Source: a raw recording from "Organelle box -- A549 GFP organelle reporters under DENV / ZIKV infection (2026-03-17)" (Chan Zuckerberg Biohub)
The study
Live A549 human lung adenocarcinoma cells, each well carrying one GFP-tagged organelle marker (NPM1, H2BC21, ACTB, SLC3A2 or G3BP1), were imaged in 3D every 6 h under Dengue virus, Zika virus or no infection (two control wells).

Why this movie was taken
It is one of 9 Dengue fields with the ACTB marker, all from well C3, in a collection recording organelle markers and cell appearance during infection; it was not chosen for a particular event. Left panel: GFP-tagged ACTB (actin cytoskeleton), a maximum projection that may not span the whole cell depth, shown with gamma 0.7 and fixed contrast; the brightest parts can saturate. Right panel: label-free phase of the same field, one plane, reconstructed from brightfield. Five frames at 0, 6, 12, 18 and 24 h after the first; 0.353 µm per pixel. Virus was added a few hours before filming; exact time and dose are not given. No channel shows which cells are infected. Cells can move, divide or detach unseen between frames. Bleaching, drift and focus are uncorrected. Fields from one well may overlap and are not independent replicates.

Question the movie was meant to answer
Do the GFP-ACTB signal, cell shape and cell number change over 24 h in a Dengue-exposed well, and would any change differ from that in uninfected or Zika wells?

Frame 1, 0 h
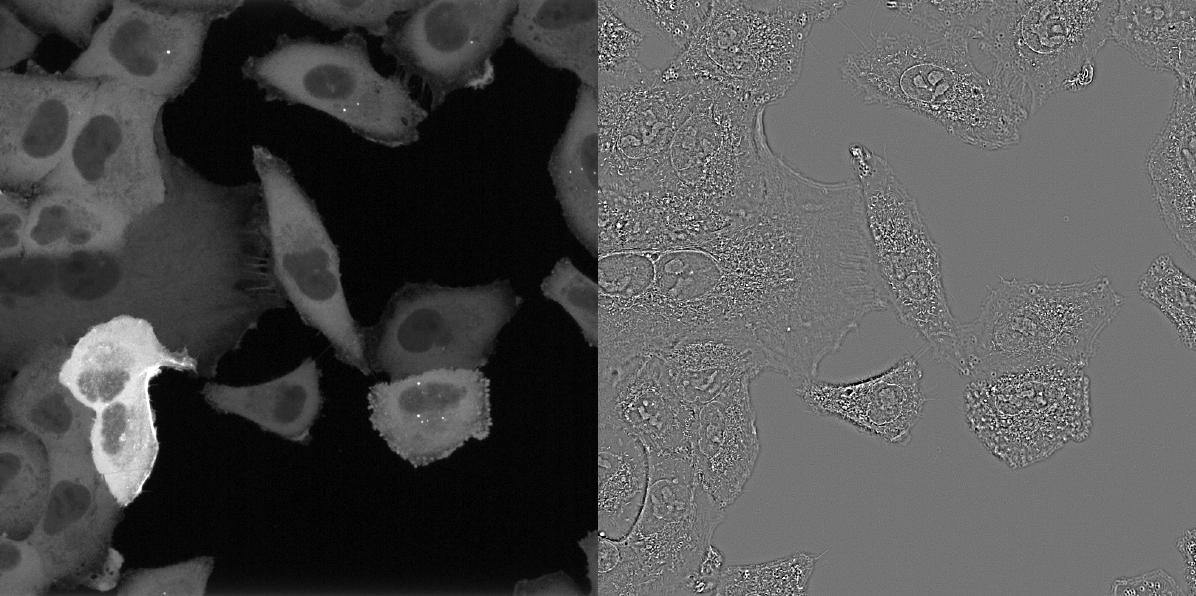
These A549 lung epithelial cells hold their shape with actin, which cycles between soluble monomers and filaments that push out the leading edge, brace the cortex and pull on adhesions. GFP-ACTB reports both pools. Here most of it is a smooth cytoplasmic haze, probably largely monomer plus filaments too fine to resolve, while nuclei are darker, consistent with the known export of actin from the nucleus. Filament-rich structures show at the margins: ruffled or knobbly edges, and thin fibres between neighbours that could be retraction fibres or filopodia. A very large, flat, apparently binucleate cell has little GFP but shows linear, stress-fibre-like texture in phase. Tagged actin varies widely between cells, and one adjoining pair, possibly sisters, is far brighter; expression differences could explain this without infection. A few cells contain small bright puncta of unknown nature.

Dengue replicates on ER-derived membranes, and other work links actin to flavivirus entry and traffic. The experiment asks whether infection alters actin, shape or survival. At this point, hours after exposure, cells are spread and attached around open space, with intact nuclei and no widespread rounding or blebbing. Overt damage is therefore absent, but which cells are infected is unknown.

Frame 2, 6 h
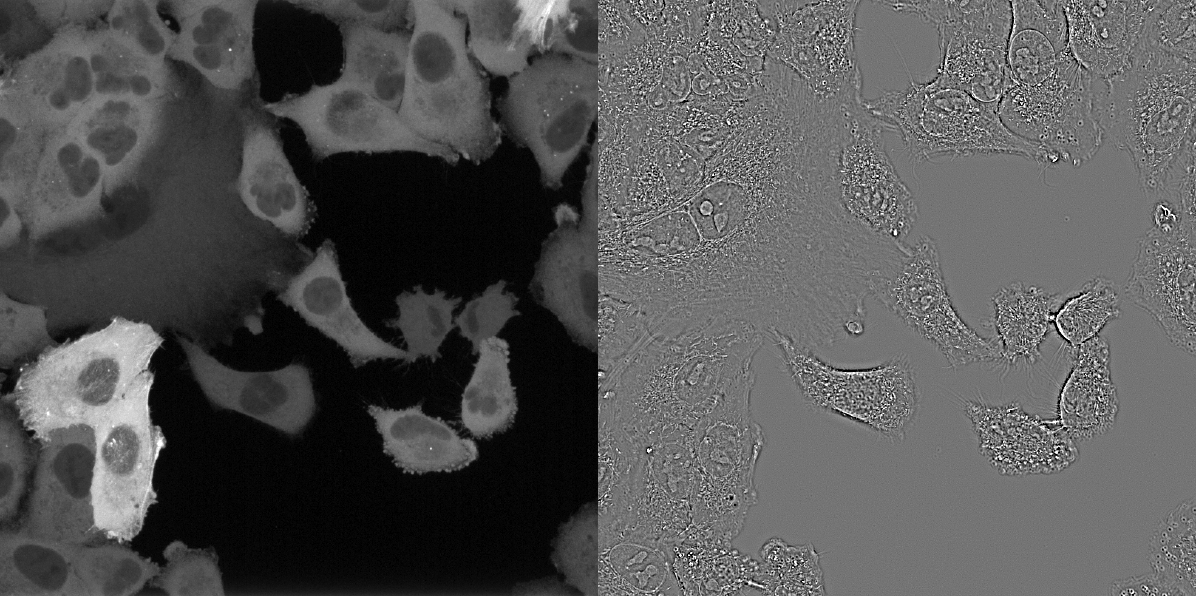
The cells are still growing and migrating rather than collapsing. Where one dim cell stood, two small cells of matching GFP-ACTB level now face each other with narrow, parallel nuclei and a bead between them in phase, probably a midbody. They are probably daughters just out of mitosis, their spiky margins fitting cortical actin that is re-spreading along retraction fibres. The two brighter cells beside them may likewise descend from the punctate cell, but division was not seen.

Elsewhere, actin-driven movement has rearranged neighbours: the upper cells now abut along a tight border, and the large flat cell has extended into the gap, losing its comb of edge fibres. A very bright, fibre-rich cell has reached the upper right margin, where none stood before, so immigration has begun. The spindle cell's identity is uncertain; the shorter cell with a lobed nucleus is the likeliest match. The bright pair persists and has spread by about a third in area, supporting stable expression differences. Several nuclei at upper left look deeply lobed, but lobing was present in some cells at 0 h and also occurs in uninfected wells, so it cannot be assigned to Dengue. Widespread rounding or loss is still absent.

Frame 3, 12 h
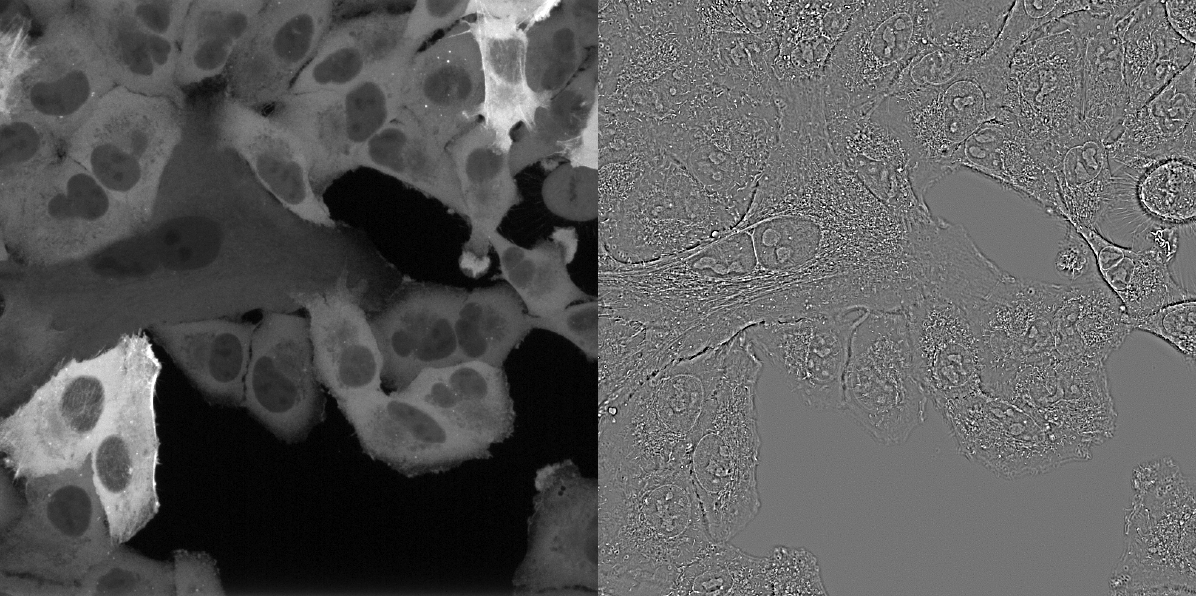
The cells are still cycling and closing ranks 12 h in. At the right, a cell has rounded up for mitosis: a dark bar across its middle fits a metaphase plate excluding GFP-ACTB, and retraction fibres radiate from it, keeping it anchored. A second rounded cell, its stage unclear, is cut by the upper corner of the field in phase. The presumed daughters from 6 h probably became the dim adjoining cells nearby, now flattened, with large lobed nuclei. If so, lobing can follow division in these cells, another reason not to read it as Dengue damage. Two similar dim cells now lie where one stood, by division or migration.

Actin-driven spreading has joined the isolated cells into a sheet, halving the open ground since 0 h, and the giant cell, its two nuclei still side by side, has pushed a very thin front out to meet them. The bright pair's free edge, already actin-rich at 0 h, has straightened, probably under a contractile bundle. The bright cell first seen at the upper margin at 6 h, or one like it, now lies further in, and others show at the right and left borders, so a mean GFP rise would partly reflect immigration. Two small actin-rich caps sit on cell margins at the right. Similar caps stood on spread cells at 0 and 6 h and occur in uninfected wells, so a collapsed ruffle or retracting edge is likelier than a dying fragment. General cell loss is not evident.

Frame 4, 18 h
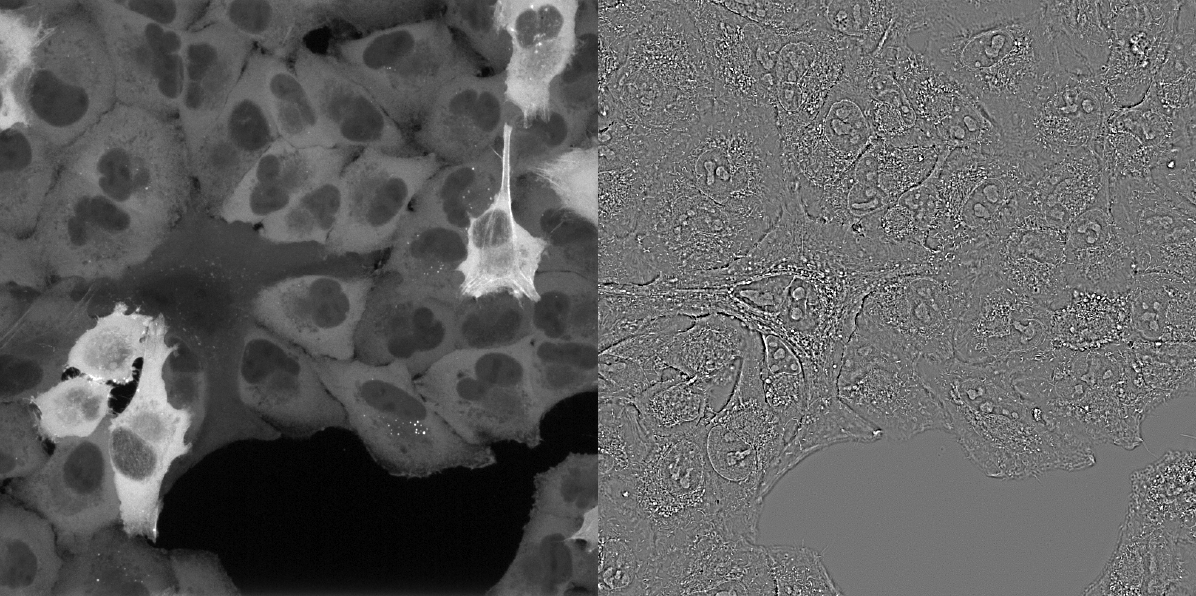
The sheet is still growing and closing its gaps, with no sign of collapse. The upper gap is now filled by flattened cells, and open ground is down to about 14% of the field. The mitotic cell has gone, and dim cells now lie in its area; it probably divided and re-spread, but its daughters cannot be singled out. A second division is likely in the bright pair: three bright cells now stand there, two of them small and compact, like recent daughters, while the group's summed GFP has barely changed, as expected if one cell split rather than a third bright cell arriving. The third has elongated and lost the straight actin edge, so that bundle was transient.

A bright cell has polarized within or over the sheet. It is probably the strap-shaped bright cell of the upper right, whose nucleus was already crossed by filaments at 12 h; that would mean nearly 60 µm of travel in 6 h, about 10 µm/h. A daughter or another immigrant remains possible. Its broad, fibre-rich front faces away from a tail about 25 µm long, probably pulled out by slow rear detachment, and filaments cross its nucleus like a perinuclear actin cap. The dim giant cell appears squeezed by its neighbours, its nuclei wedge-shaped in phase with granules packed around them, yet it extends along the lower free edge.

The small actin-rich caps are gone, fate unknown. In phase, one cell beneath the polarized cell is densely beaded, and a small cluster of coarse vesicles lies in the upper bright cell. Lobed nuclei and puncta persist, but none of these identifies infection.

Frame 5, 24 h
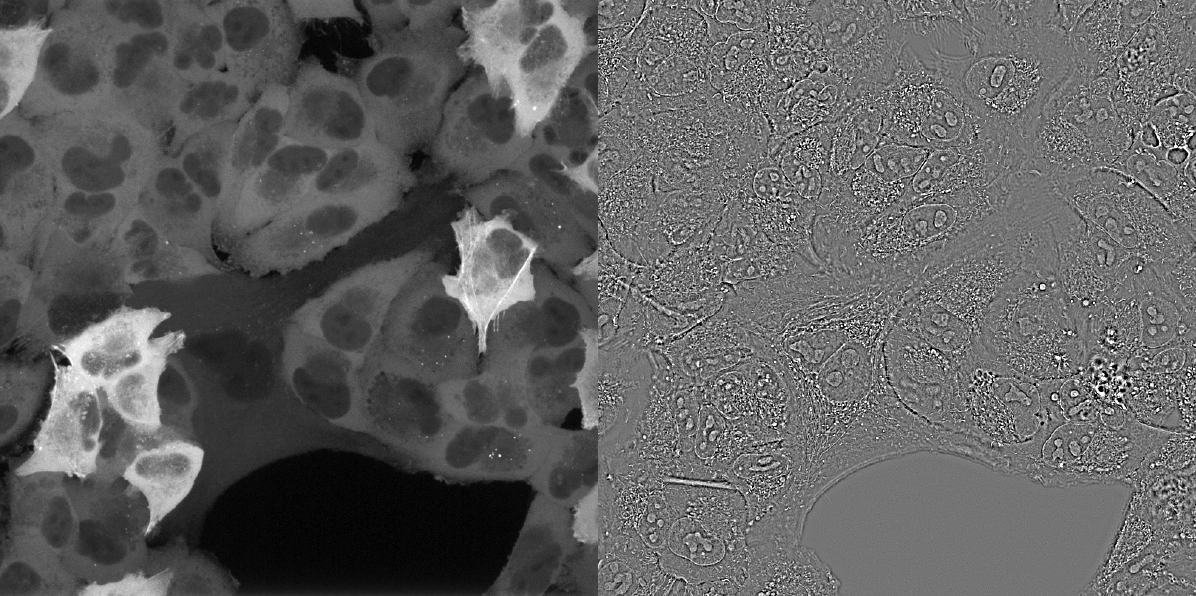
Vacuoles are the new feature at 24 h, in a sheet that is otherwise still remodelling rather than collapsing. A flattened cell at upper right holds several vacuoles, some about 6 µm across, beside an intact nucleus. They exclude GFP-ACTB, so they are probably fluid-filled compartments in an attached cell rather than debris. A coarse vesicular clump has also appeared on the right, with little trace in the actin signal, so it could be vesicles or debris lying on the cells. At the same time, several cells in another field of this Dengue well have honeycomb vacuoles, and two uninfected fields show none like them. ER-derived vacuoles are known in Zika infection (PMC6971992). This makes infection a candidate, but without a viral marker local stress fits too.

The giant dim cell has re-spread and its paired nuclei are less wedged; thin cytoplasm, probably its own, runs between the neighbouring groups and along the lower free edge. That edge is now a smooth concave arc where ruffled cells stood before, suggesting tension between anchored ends, and the lower gap has shrunk by more than a quarter. A small gap at the top has widened, crossed by fine retraction-like fibres, so closure is not one-way.

The bright polarized cell, almost unchanged in area and summed GFP and so probably the same one, has flipped: its long tail is gone, and a short tail fed by thick, probably contractile actin bundles now points the opposite way, where its front had been. The bright left-hand group has re-spread, sealed its internal gap and appears to hold four nuclei, through division, migration or binucleation. No general actin collapse or cell loss appears.

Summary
These A549 cells use actin to spread, adhere, migrate and divide, cycling it between a soluble pool (probably much of the GFP-ACTB haze) and filaments at edges, fibres and tails. At 0 h they were spread around open space. By 6 h neighbours had regrouped, two small facing cells were probably fresh daughters, and a very bright cell had reached the upper margin. At 12 h one cell was rounded in apparent metaphase, held by retraction fibres, while spreading joined isolated cells into a sheet. By 18 h the upper gap had closed, the mitotic cell was gone, a bright pair had become three without a rise in summed GFP, and a bright cell was polarized with a long tail. At 24 h that cell, matched by area and GFP, had a short tail pointing the opposite way. The thin giant cell probably lined the shrinking lower gap with a smooth concave edge, suggesting tension, while a small top gap widened. Vacuoles appeared in a cell at upper right, with a coarse vesicular clump on the right. Growth and remodelling dominated; links between frames are uncertain because 6 h passes unseen.

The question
The movie answers this partly. Cell number rises: nuclei counted by eye go from about 23 to just over 50, through division and immigration, and open ground falls from 43% to about 10%. Two uninfected fields, one from each control well, fill in as much or more, so crowding and the change in shape need no virus. GFP-ACTB shows no general loss or collapse. The mean over the field rises by about 86%, mostly because cells cover more area, with about a third of the rise from very bright cells; ordinary cells rise modestly, from a lower start, to a level like that in the uninfected fields. Lobed nuclei and bright cells also occur without infection. What may differ is late vacuolation: one cell here and several in a second Dengue field at 24 h, but none like them in the two uninfected fields; a third Dengue field shows at most a coarse cluster. One Zika field looks more disturbed, with curved cavities beside nuclei and slightly lower GFP in ordinary cells. These are single fields from few wells with infected cells unmarked, so they suggest a difference but do not establish one.

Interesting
1. Bright cells stay bright and stand in small groups through 24 h, and uninfected wells have them too. This could be an inherited expression state or a different number of tagged copies. Persistence is fairly certain; the cause is not. Sort bright and dim cells, regrow them, and measure copy number and total actin. This would also test whether high tagged actin alters motility.

2. The giant, apparently binucleate cell stays dim, yet spreads repeatedly and probably forms the gap edge at 24 h. It may be polyploid, and thinness alone could lower its signal. I am moderately confident in its identity. DNA content, integrated 3D GFP and myosin staining, with laser cutting of the edge, would test ploidy, expression and tension.

3. Vacuoles that exclude actin appear at 24 h in attached cells of two Dengue fields. Swollen ER, as reported for Zika (PMC6971992), swollen endosomes or crowding stress could explain them. That the vacuoles are real is fairly certain; their origin and link to Dengue are not. Stain viral antigen with ER and endosome markers, and score vacuolated cells blind across all fields and several wells per condition.

